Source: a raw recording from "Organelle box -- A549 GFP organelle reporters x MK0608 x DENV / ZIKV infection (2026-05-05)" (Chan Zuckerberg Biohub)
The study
Live A549 human lung adenocarcinoma cells, each well carrying one GFP organelle marker and one mCherry virus reporter, are imaged on a spinning-disk confocal with or without dengue or Zika virus, and with the antiviral MK-0608 or its solvent DMSO. The collection pairs organelle markers with virus sensors across these conditions.

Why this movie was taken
It is one of 16 fields of well F4 (Zika virus plus DMSO, the vehicle); uninfected wells with DMSO (F2) or MK-0608 at 30 µM (F3) are for comparison. It was not chosen for what it shows. Top left: GFP-TOMM20 (mitochondrial outer membrane), maximum projection that may not span the cells' depth. Top right: label-free phase, one plane. Bottom left: mCherry pAL17, a ZIKV translocation sensor; from general knowledge, such sensors are anchored in the endoplasmic reticulum and enter the nucleus if cut by the viral protease. Bottom right: merge, GFP green, mCherry magenta. Four frames, at 0, 6, 12 and 18 h after the first; filming began a few hours after virus addition, dose not given. 0.353 µm per pixel. Fluorescence has gamma 0.7 and fixed contrast; bright parts can saturate. No bleaching, drift or focus correction. Cells can move, divide or detach unseen between frames.

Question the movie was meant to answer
Do the sensor's location, the mitochondria and the cells' appearance change over 18 h in the Zika-exposed well, and in which cells?

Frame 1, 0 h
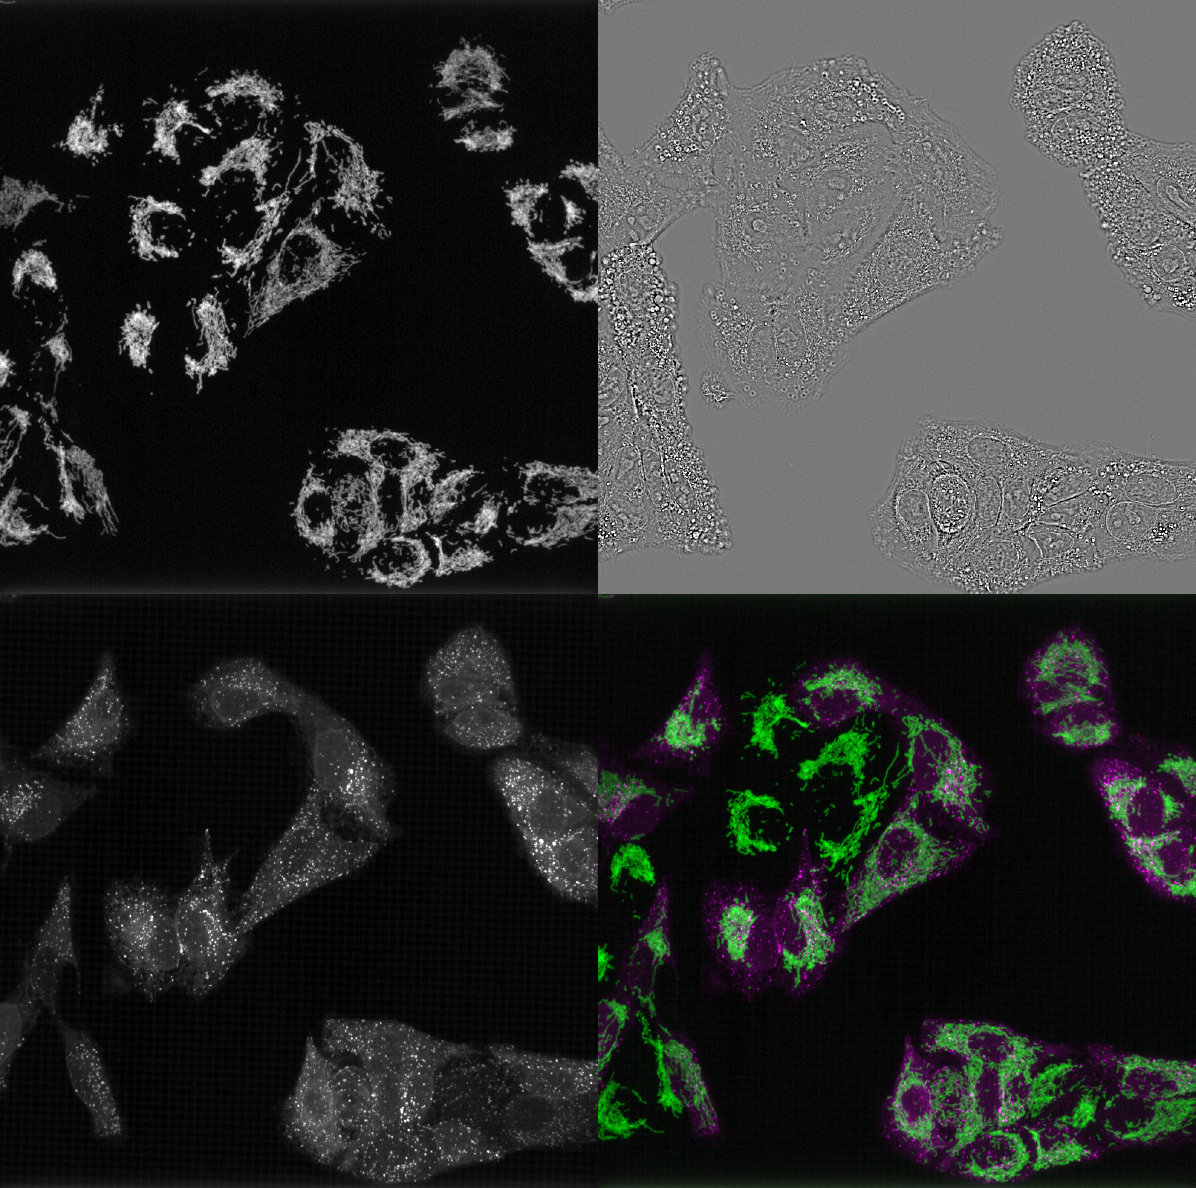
These A549 cells, epithelial-like and growing in flat islands, are being watched for the switch from entry to viral replication. Zika is known to translate its genome as one polyprotein at the endoplasmic reticulum, where the viral protease NS2B-NS3 cuts it and membranes are remodelled into replication sites. The pAL17 sensor is probably tethered there until that protease frees its mCherry to enter the nucleus, as in a published ER-anchored flavivirus reporter (PMC9640912), so nuclear signal would report protease activity, not mere virus contact. TOMM20 tracks mitochondria, which supply ATP and host MAVS antiviral signalling; their shape reflects the balance of fusion and fission.

At this first time point, the cells show little sign of infection. Most sensor-positive cells hold mCherry as a cytoplasmic haze with bright puncta, and their nuclei are about as bright as that haze or dimmer; uninfected cells look the same, puncta included. One cell cut by the left field edge has a nucleus brighter than its thin visible cytoplasm, too little of it to call. Several cells in the central island have mitochondria but almost no sensor, so they cannot report protease activity. Mitochondria form threadlike networks, often crescents beside the nucleus, with some short pieces. One lower-island cell is domed, with mitochondria spread through it, perhaps approaching division. The left-hand group is rich in refractile vesicles or droplets, as are many uninfected cells, so these cannot be assigned to Zika.

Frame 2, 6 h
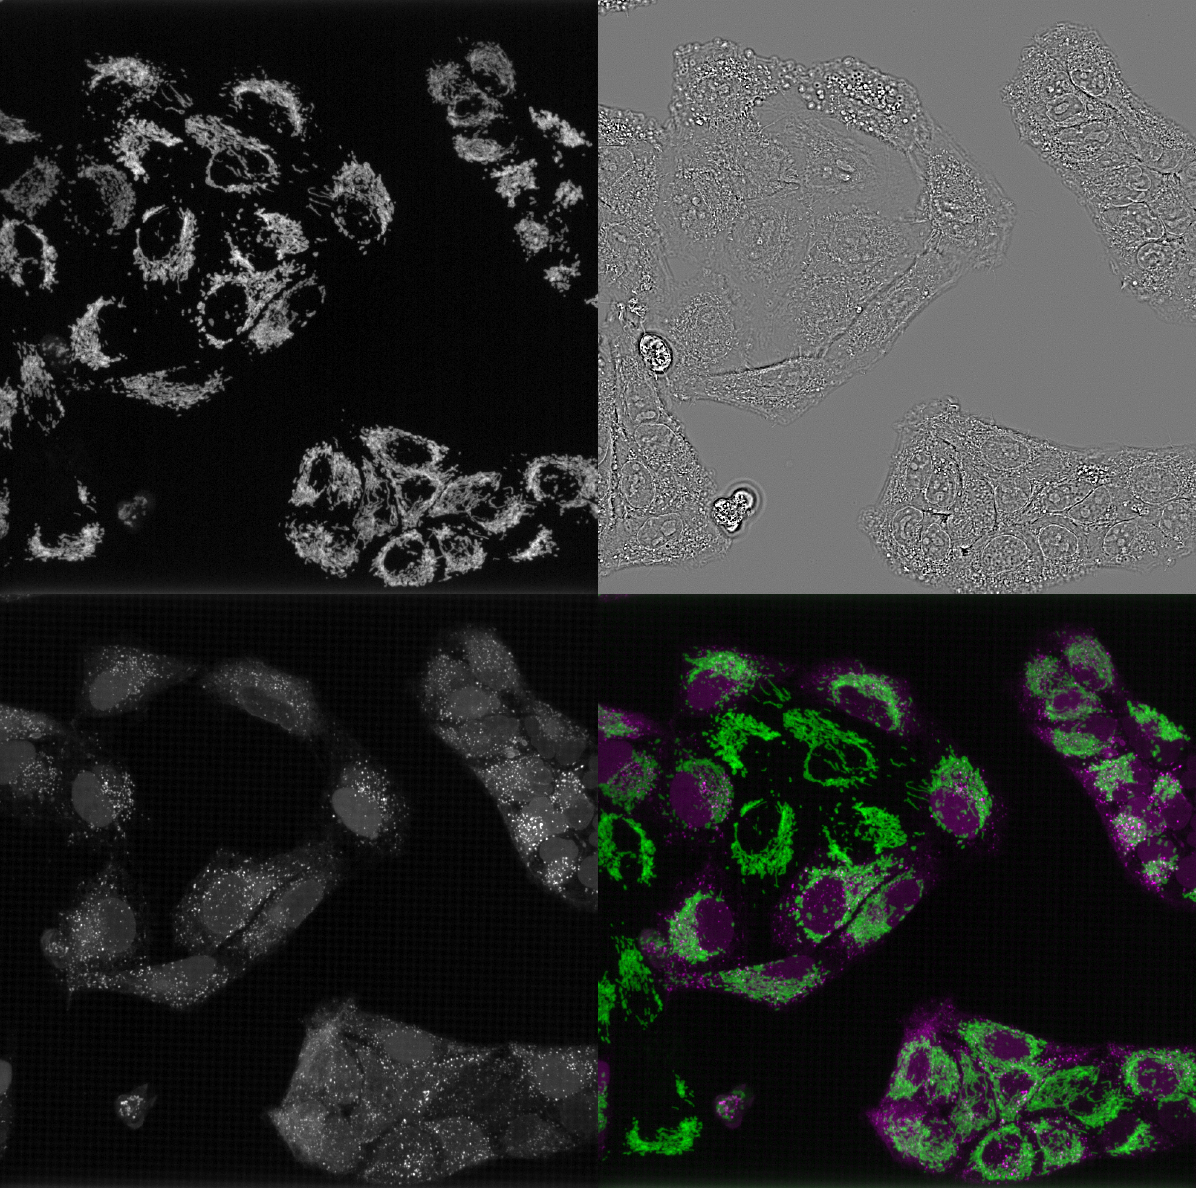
Some sensor-carrying cells have now probably crossed from viral entry to making active protease. In the clearest cases, at the left and right ends of the central island's margin and in a cell at the left field edge, the nucleus is two or more times brighter than the surrounding haze, whereas nuclei in uninfected wells stay close to their cytoplasm. This is what release of mCherry from its ER anchor by NS2B-NS3 would give; a related dengue reporter began moving about 8 h after infection (PMC9640912). Cytoplasmic haze and puncta persist, so release looks partial. The response is uneven: other central cells, most of the upper-right island and much of the lower island have nuclei that match or only modestly exceed their cytoplasm. Cells lacking sensor remain uninformative.

Mitochondria are shorter in much of the central island, where rods and dots replace many long threads, while the lower island keeps filaments. This suggests fission outpacing fusion. Sensor-negative cells show it too, but they may be infected without being able to report it. Uninfected cells filmed the same way gained few or no extra free mitochondrial ends by this time, so imaging stress alone is a less likely cause.

Two spindly sensor-positive cells of the left group are gone, and two compact, refractile bodies now lie beside it, both with sensor and only faint TOMM20. They are probably dying cells, perhaps those two; the cause is unknown. In the lower island the domed cell is gone and four nuclei crowd that end, so it probably divided, unseen. Cells moved too much for secure one-to-one tracking.

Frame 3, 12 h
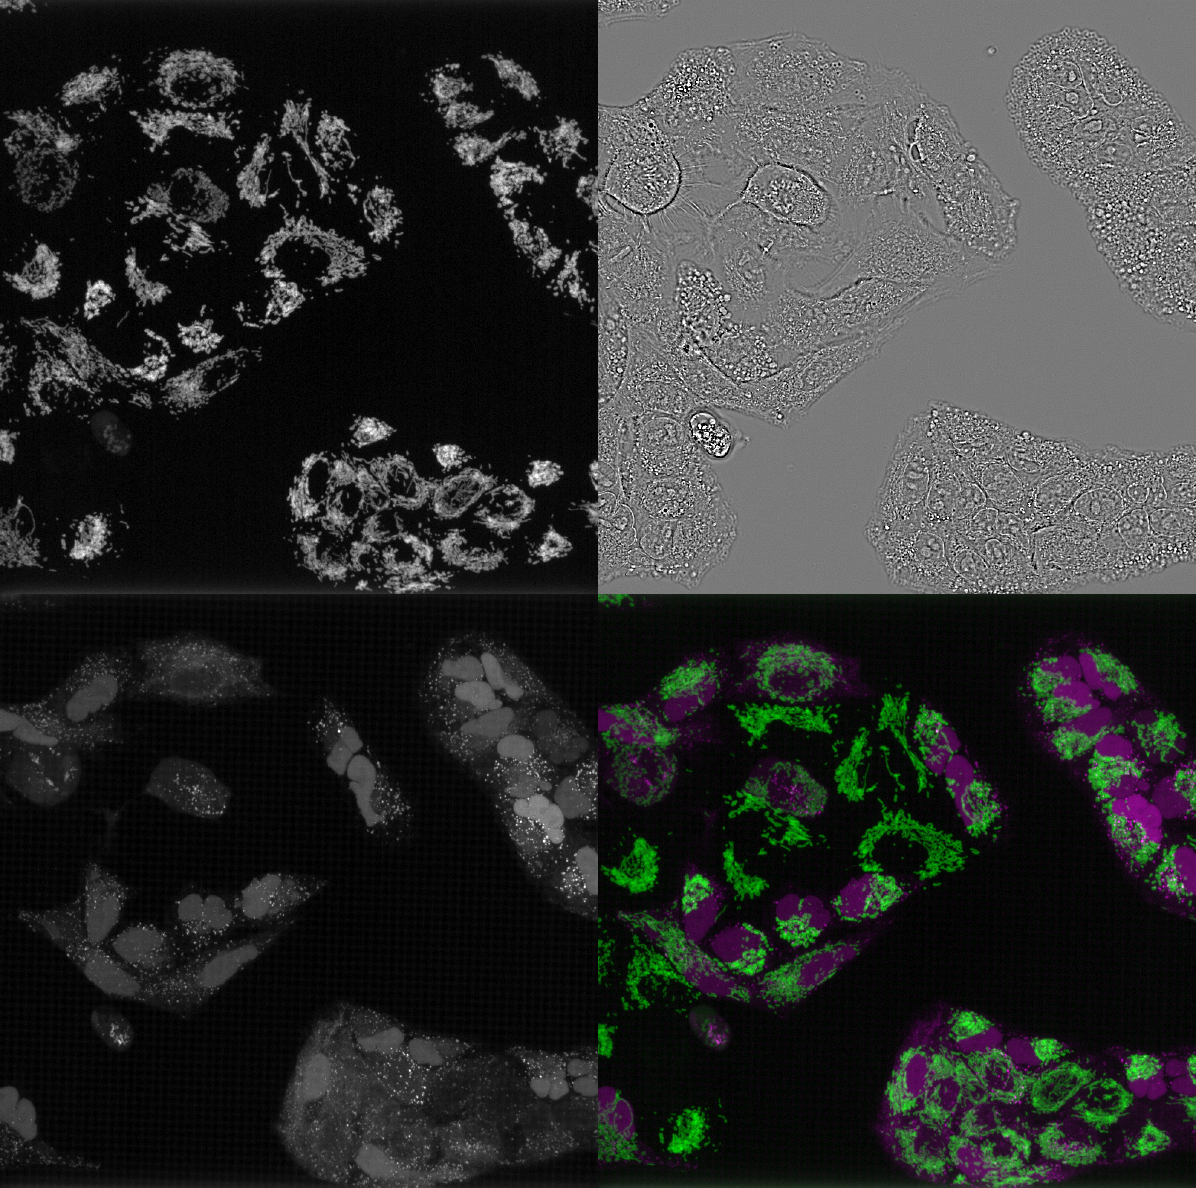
Protease activity has probably spread to more cells and grown stronger. In the upper-right island and along the central island's lower margin, the sensor now fills most nuclei two to three times more brightly than a dimmer cytoplasm, consistent with cleavage outpacing new tethered sensor; nuclei in uninfected wells do not fill. The lower island lags: mainly edge cells have bright nuclei, while many interior ones still match their cytoplasm.

The switched cells have also reorganised: many nuclei are indented or lobed, with mitochondria drawn into a compact mass beside them. Lower-island cells without nuclear sensor mostly keep spread networks, and so do uninfected cells, tying clumping to infection better than to imaging stress. In other Zika-infected A549 cells, replication vesicles and modified ER gather on one side of the nucleus at the microtubule-organizing centre, inside a vimentin cage (PMC13288479); such a mass may be denting the nucleus and gathering mitochondria here, though none of it is labelled. Several sensor-negative cells retain long threads, so fission is not uniform across the central island.

Coarse refractile vesicles fill switched cells in the lower-left of the central island, but similar droplets occur in uninfected cells, so they are weak evidence of vacuolation. Two rounded cells with sensor and faint TOMM20 throughout, both still held by fine processes or retraction fibres, may be in mitosis, when nuclear location is unreadable, or may be contracting.

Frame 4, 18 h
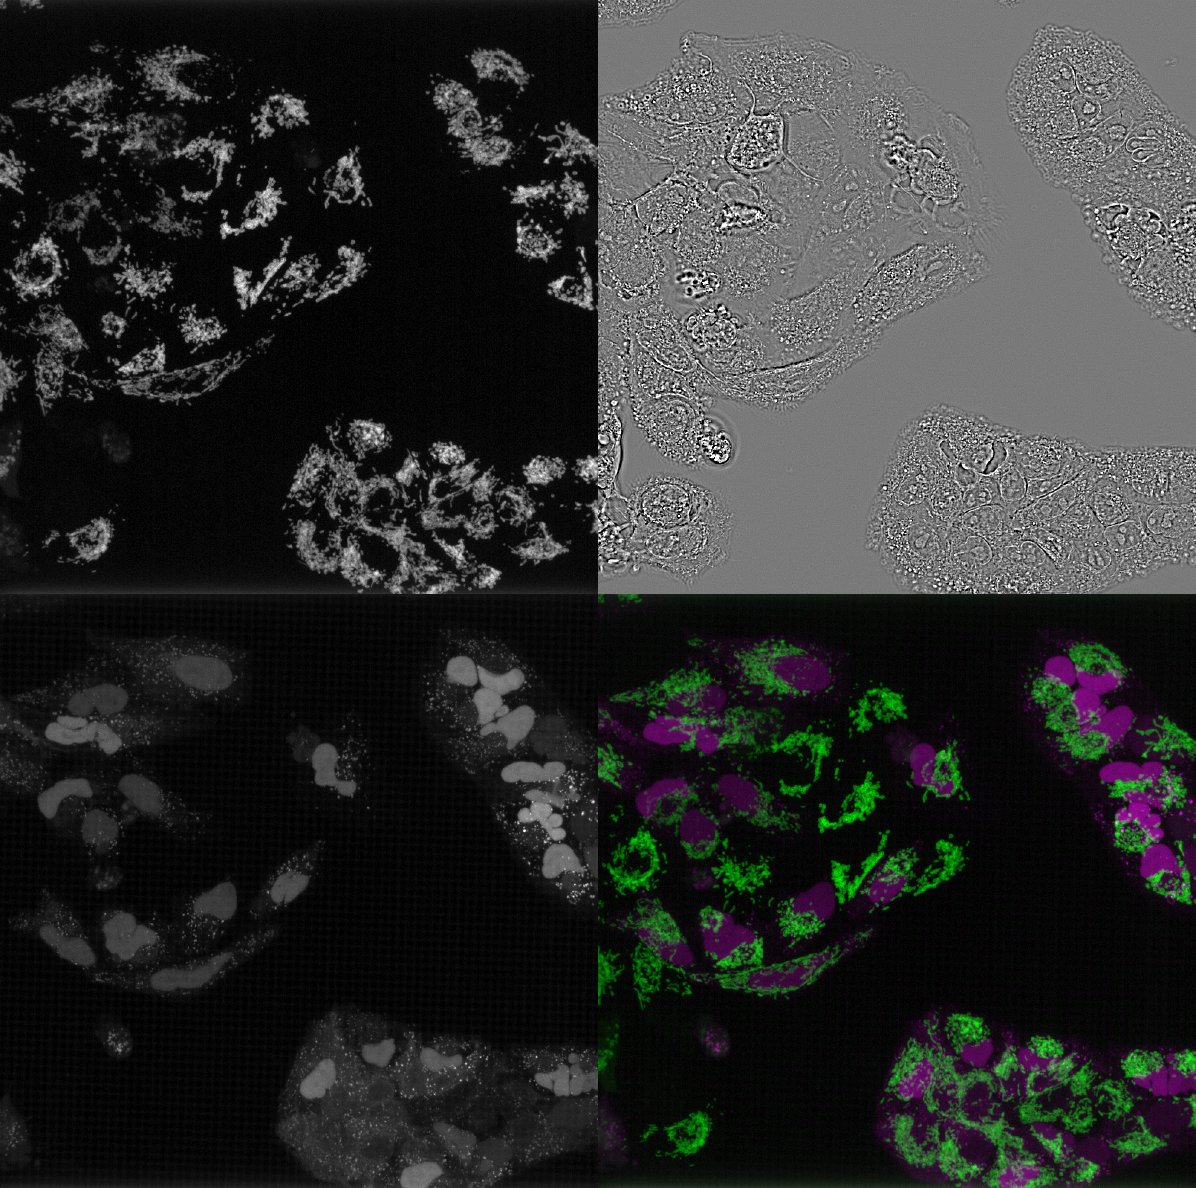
Protease activity appears sustained, and damage is spreading. In the upper-right island, nuclear sensor is brighter still and the nuclei are deeply lobed or kidney-shaped; in the central island, nuclei are about as bright as before but the cytoplasm around them has emptied further. Large clear vacuoles now ring compact, granular masses holding the clumped mitochondria of some upper-right switched cells, and similar cavities lie beside a switched nucleus at the lower island's upper edge. At the central island's right margin, a switched pair has split in fate: one has probably collapsed into a refractile remnant with little sensor and almost no TOMM20, while its partner keeps a bright, lobed nucleus and mitochondria amid large vacuoles. More compact, refractile cells lie inside that island. Such cavities are absent from the uninfected fields compared and present in other fields of this Zika well, fitting Zika cytopathic effect; in other cells, Zika causes ER-derived vacuoles and paraptosis-like death (PMC6971992). Here neither the vacuoles' origin nor death is directly reported.

The lower island still lags, with the brightest nuclei at its edge and only a few dimmer ones further in, yet its mitochondria have lost many neat perinuclear networks to shorter, clumped pieces. Sensor-negative central cells, threadlike at 12 h, are also more compact. Uninfected cells keep threads after the same 18 h of filming, so imaging stress is an unlikely cause; infection not yet detected, or signals from infected neighbours, could explain it.

Near where the two rounded cells stood, several spread cells with similarly faint TOMM20 have sensor-filled nuclei, which suggests division, but a contracted faint cell lies close by, so this remains uncertain.

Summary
Zika is known to translate its genome at the ER, where its protease processes the polyprotein and replication sites form. The pAL17 sensor probably reports that protease, by releasing mCherry into the nucleus. At 0 h, the sensor was mainly a cytoplasmic haze with puncta, as in uninfected cells, nuclei rarely outshone their cytoplasm, and many mitochondria formed threadlike networks. By 6 h, some cells at the central island's margin and at the left had clearly sensor-filled nuclei, while two spindly sensor-positive cells had gone and two compact, probably dying bodies had appeared. By 12 h, nuclei were two to three times brighter than cytoplasm in most upper-right cells and along the central island's lower margin. Many of these nuclei were lobed, with mitochondria compacted beside them. By 18 h, the upper-right nuclei were brighter and more deformed, and large clear vacuoles and contracted cells had appeared, consistent with cytopathic effect. The lower island lagged, switching mainly at its edge. Mitochondrial compaction eventually reached some cells without nuclear sensor, so it is not specific to detected protease activity. Most cells remained attached; a few probably divided.

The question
The movie answers it largely. Sensor relocation is clear: absent or ambiguous at 0 h, present in some sensor-positive cells at 6 h, and strong at 12 and 18 h in the upper-right and central islands and at the lower island's edge. Many lower-island interior cells had not clearly switched by 18 h. In three uninfected fields (two with DMSO, one with MK-0608), nuclei stayed smooth and unfilled, mitochondria stayed threadlike, islands filled in, and the large vacuoles did not appear; two other fields of this Zika well showed filling, lobing, vacuoles and contraction. The combined change therefore goes with virus exposure, although one well per condition was compared and viral RNA or protein was not seen. Refractile droplets and sensor puncta occur in uninfected cells and are not signs of infection. Sensor-negative cells cannot be scored, and cells were not tracked individually.

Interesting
Nuclei become notched, with mitochondria gathered beside them, in Zika-exposed but not uninfected fields. In other infected A549 cells, replication vesicles and modified ER gather at the microtubule-organizing centre inside a vimentin cage (PMC13288479), which may press on the nucleus here. The shape change is clear, but its cause is uncertain, and clustered nuclei in one cell could look similar. Stain lamin, ER, dsRNA, vimentin, tubulin and cell borders, then compare MK-0608-treated infected cells.

The lower island switches mainly at its edge. Edge cells may receive more virus, or interior cells may be protected by crowding or interferon. The pattern is probably not general: in a denser field of the same well many interior cells switched while some edge cells did not, so a local, patchy start of infection is as likely. Map nuclear signal against distance from the edge across all 16 fields, with viral RNA staining and JAK inhibition.

Rounded cells at 12 h are followed at 18 h by nearby spread cells with sensor-filled nuclei. Cells with active protease may still divide, or division itself may let sensor into nuclei. Division is plausible but unproven, as a contracted cell also lies nearby. Film every 10 minutes, including uninfected dividing cells and a cleavage-resistant sensor.

